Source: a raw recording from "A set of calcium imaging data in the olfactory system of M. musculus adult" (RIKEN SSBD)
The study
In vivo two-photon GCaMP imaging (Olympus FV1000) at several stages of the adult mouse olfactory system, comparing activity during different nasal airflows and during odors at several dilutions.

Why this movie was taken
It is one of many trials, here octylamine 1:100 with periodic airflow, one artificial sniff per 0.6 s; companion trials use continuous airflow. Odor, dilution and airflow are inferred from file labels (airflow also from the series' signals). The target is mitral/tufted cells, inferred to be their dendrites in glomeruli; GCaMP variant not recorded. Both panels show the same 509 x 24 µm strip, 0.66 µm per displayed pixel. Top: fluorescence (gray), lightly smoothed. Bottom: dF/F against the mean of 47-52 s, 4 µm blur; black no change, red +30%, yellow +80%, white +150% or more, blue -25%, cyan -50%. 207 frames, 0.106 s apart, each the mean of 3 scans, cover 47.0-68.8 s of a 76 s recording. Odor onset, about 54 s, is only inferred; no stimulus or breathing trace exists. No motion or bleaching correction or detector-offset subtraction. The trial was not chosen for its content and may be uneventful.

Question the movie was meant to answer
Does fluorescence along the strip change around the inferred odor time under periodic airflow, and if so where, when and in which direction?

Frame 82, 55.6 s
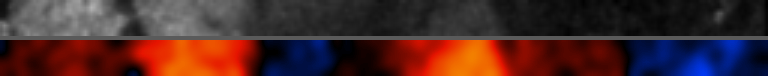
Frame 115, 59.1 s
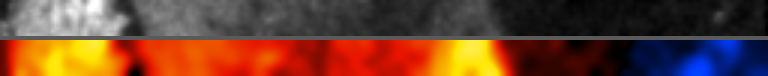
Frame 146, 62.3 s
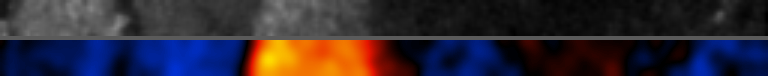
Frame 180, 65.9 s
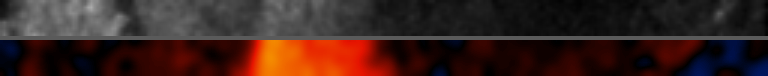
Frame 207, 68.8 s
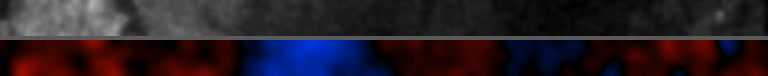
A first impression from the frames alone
Sniff responses several times larger than before odor return after one missed sniff, recruit the second glomerulus late, and fade over about 5-7 s. Seen: after the last volley (60.0-60.1 s) both glomeruli are below baseline at 60.7 s. The farther one then pulses alone (61.3, 61.9 and 62.3 s) while its neighbour is still depressed. The neighbour joins from 62.6 s, and both fade by 67-68 s. From the notes, farther-glomerulus peaks reach up to +93%, against 15-24% before odor, and its peaks at 61.3, 61.9 and 62.5 s stay on the 0.6 s grid set before odor, so the rhythm was not reset. The other periodic trial repeats the pulses and the continuous-airflow companions lack them. Inference: a temporary gain increase in airflow-driven (mechanosensory) input or release from inhibition, or octylamine residue carried by each sniff. The silent sniff argues against simple persistence of the odor volley, but the airflow may itself have paused when the odor valve closed.

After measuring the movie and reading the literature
Sniff responses grow temporarily after an odor ends
In both trials with artificial sniffs, two neighbouring relay spots in a mouse's smell center responded to each sniff two to three times more strongly for several seconds after a strong odor ended than before it, though traces of leftover odor could still be the cause.

The deciding tests are missing: no odor or airflow trace exists, so whether the late sniffs were odor-free is unknown. What follows separates what is seen from what is inferred.

Seen: before the odor, some glomeruli pulse with each artificial sniff, most clearly the farther one (G2), its neighbour (G1) and a dim region to the right (Rt). In continuous airflow these pulses are absent. After ten odor volleys G2 sinks below baseline, one expected sniff evokes nothing, and then the pulses return enlarged. In G2, 13 of 13 post-odor cycles here and 12 of 12 in the repeat exceed the largest pre-odor cycle; in G1, 7 of 13 and 9 of 12. The other three regions show at most one such cycle per trial. Modulation reaches 2.4 and 3.1 times normal in G2, 2.1 and 2.9 times in G1. Decay is slower than first described: G2 is still 1.4 and 2.0 times normal when the clips end.

Timing gives partial help. Odor makes G1 peak 170 ms earlier in the sniff; afterwards, in 10 of 10 windows, its pulses lie nearer the pre-odor phase. Several measurements are less friendly. G2's odor shift is too small to be decisive, and in this trial its phase drifts to the odor value. The first G1 excess (-106 ms) lies between sniff and odor. Pulse width returns in G2 but not in G1.

Inference: odor temporarily raises the gain of airflow-driven input in these two glomeruli. The strongly odor-driven L and G3 gain nothing, and Rt, though sniff-driven, is not enlarged, so stronger airflow in general is unlikely. G1's late entry needs no special recruitment: in both continuous trials it is depressed for two seconds and then overshoots.

The rival, nearly as likely, is octylamine lingering in nose or tubing and entering with each sniff. Weak odor gives later responses, G2 may be the most sensitive glomerulus, and steady flow could wash odor away. The silent sniff does not help to choose: all measurable sniff-responsive regions miss it, which fits a brief airflow gap as the valve closes.

Display, drift, frame averaging and excerpting cannot easily produce a change confined to two regions and to periodic trials, but the excerpt hides full recovery.

The nearest paper opened, PMC13066794, reports inverted post-odor OFF activity in bulb glomeruli. What remains new is the enlargement of sniff-locked pulses in odor-excited glomeruli. The probable source paper is not open and may plot these trials. The evidence is two trials of one field.

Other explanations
1. Residual octylamine inhaled with each sniff (about 38%).
For: both amplified glomeruli are odor-driven; decay over seconds; a sticky amine (established knowledge); slow clearance when air moves only in sniffs would explain absence in continuous flow; intermediate early G1 phase and lag; G2 phase in main reaches the odor value.
Against: G1 mostly at sniff phase; no upward change in L or G3; G2 not largest on the first sniff; G1 returns late. Each objection is escapable: low concentration lengthens latency, G2 may be the most sensitive, and post-odor inhibition could mask G1 and G3.

2. Changed airflow after valve switching (about 10%).
For: one skipped cycle suggests the line is disturbed.
Against: Rt, L and G3 modulation is not increased; the effect decays over seconds. Glomerulus-specific flow sensitivity is not excluded.

3. Circuit rebound or disinhibition independent of airflow (about 10% alone).
For: G1 overshoots in 2 of 2 continuous trials.
Against: G2 overshoots only about +0.1 F0 there, and is depressed while its periodic pulses are largest. It may contribute to G1.

4. Motion, saturation, averaging or display artefact (about 2%).
Against: drift <=0.5 px, <0.1% saturated pixels and no repeated frames, every block in G2 and G1 but no more than 1 cycle per trial elsewhere, absent in continuous trials.

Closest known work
Nearest opened: PMC13066794. Mouse glomerular mitral/tufted imaging shows persistent post-odor OFF activity, anticorrelated with the ON response, an 'afterimage'. Same: a seconds-long post-odor change in M/T glomeruli. Differs: in the passages read, no artificial sniffing, no gain of sniff-locked responses and no phase comparison; its OFF patterns are inverted, whereas G2 and G1 here are odor-excited. Left as new: the 2-3x enlargement of sniff-locked pulses in 2 of 5 regions, absent in continuous flow, with G1 mostly back at sniff phase.

Patterson et al. 2013 PNAS (not opened; title via): odor afterimage. Possibly nearer; a lead only.

Iwata et al. 2017 Neuron (not open): probable source; airflow-driven phase and odor phase shift.

PMC13116878 (opened): basal glomerular activity depends partly on airflow. No post-odor gain in the passages read.

PMC12506969 (opened): nasal airflow sensing and OB inhibition; none in the passages read.

PMC3027679 (opened): imposed nasal airflow paces rat M/T cells; none in the passages read.

PMC3578271 (opened): juxtaglomerular odor-OFF calcium responses; different cells.

PMC6397952 (opened): M/T cells signalling concentration decrements between sniffs; a single-sniff change signal.

PMC6056506 (opened): amine receptors set thresholds; no octylamine result found.

Wu et al. 2017 (PMC6596515): attempted, not open.

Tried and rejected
- Drift, saturation, repeated frames: none that matter.
- Averaging and excerpting: 3-scan frames give about 5.6 samples per sniff, which blunts peaks alike before and after and cannot create a 2-3x change in two regions only (inference). The dF/F baseline (47-52 s) does not affect within-trial ratios. The excerpt hides recovery after 68.8 s and earlier trial history.
- General airflow increase: Rt, L and G3 not amplified.
- G1 pulses as light spilling from G2: G1 peaks later, with its own amplitude time course.
- G2 phase and width as proof of sniff-type pulses: withdrawn. G2 phase is period-sensitive and in main reaches the odor value; G1 width does not return.
- The skipped sniff as evidence against odor persistence: rejected.
- 'Both fade by 67-68 s': not for G2.
- Contamination building up between trials: pre-odor G2 modulation does not grow (0.75 to 0.69 F0), if file numbers follow trial order.
- Continuous-flow absence as proof against residue: not accepted, since steady flow may clear odor faster.

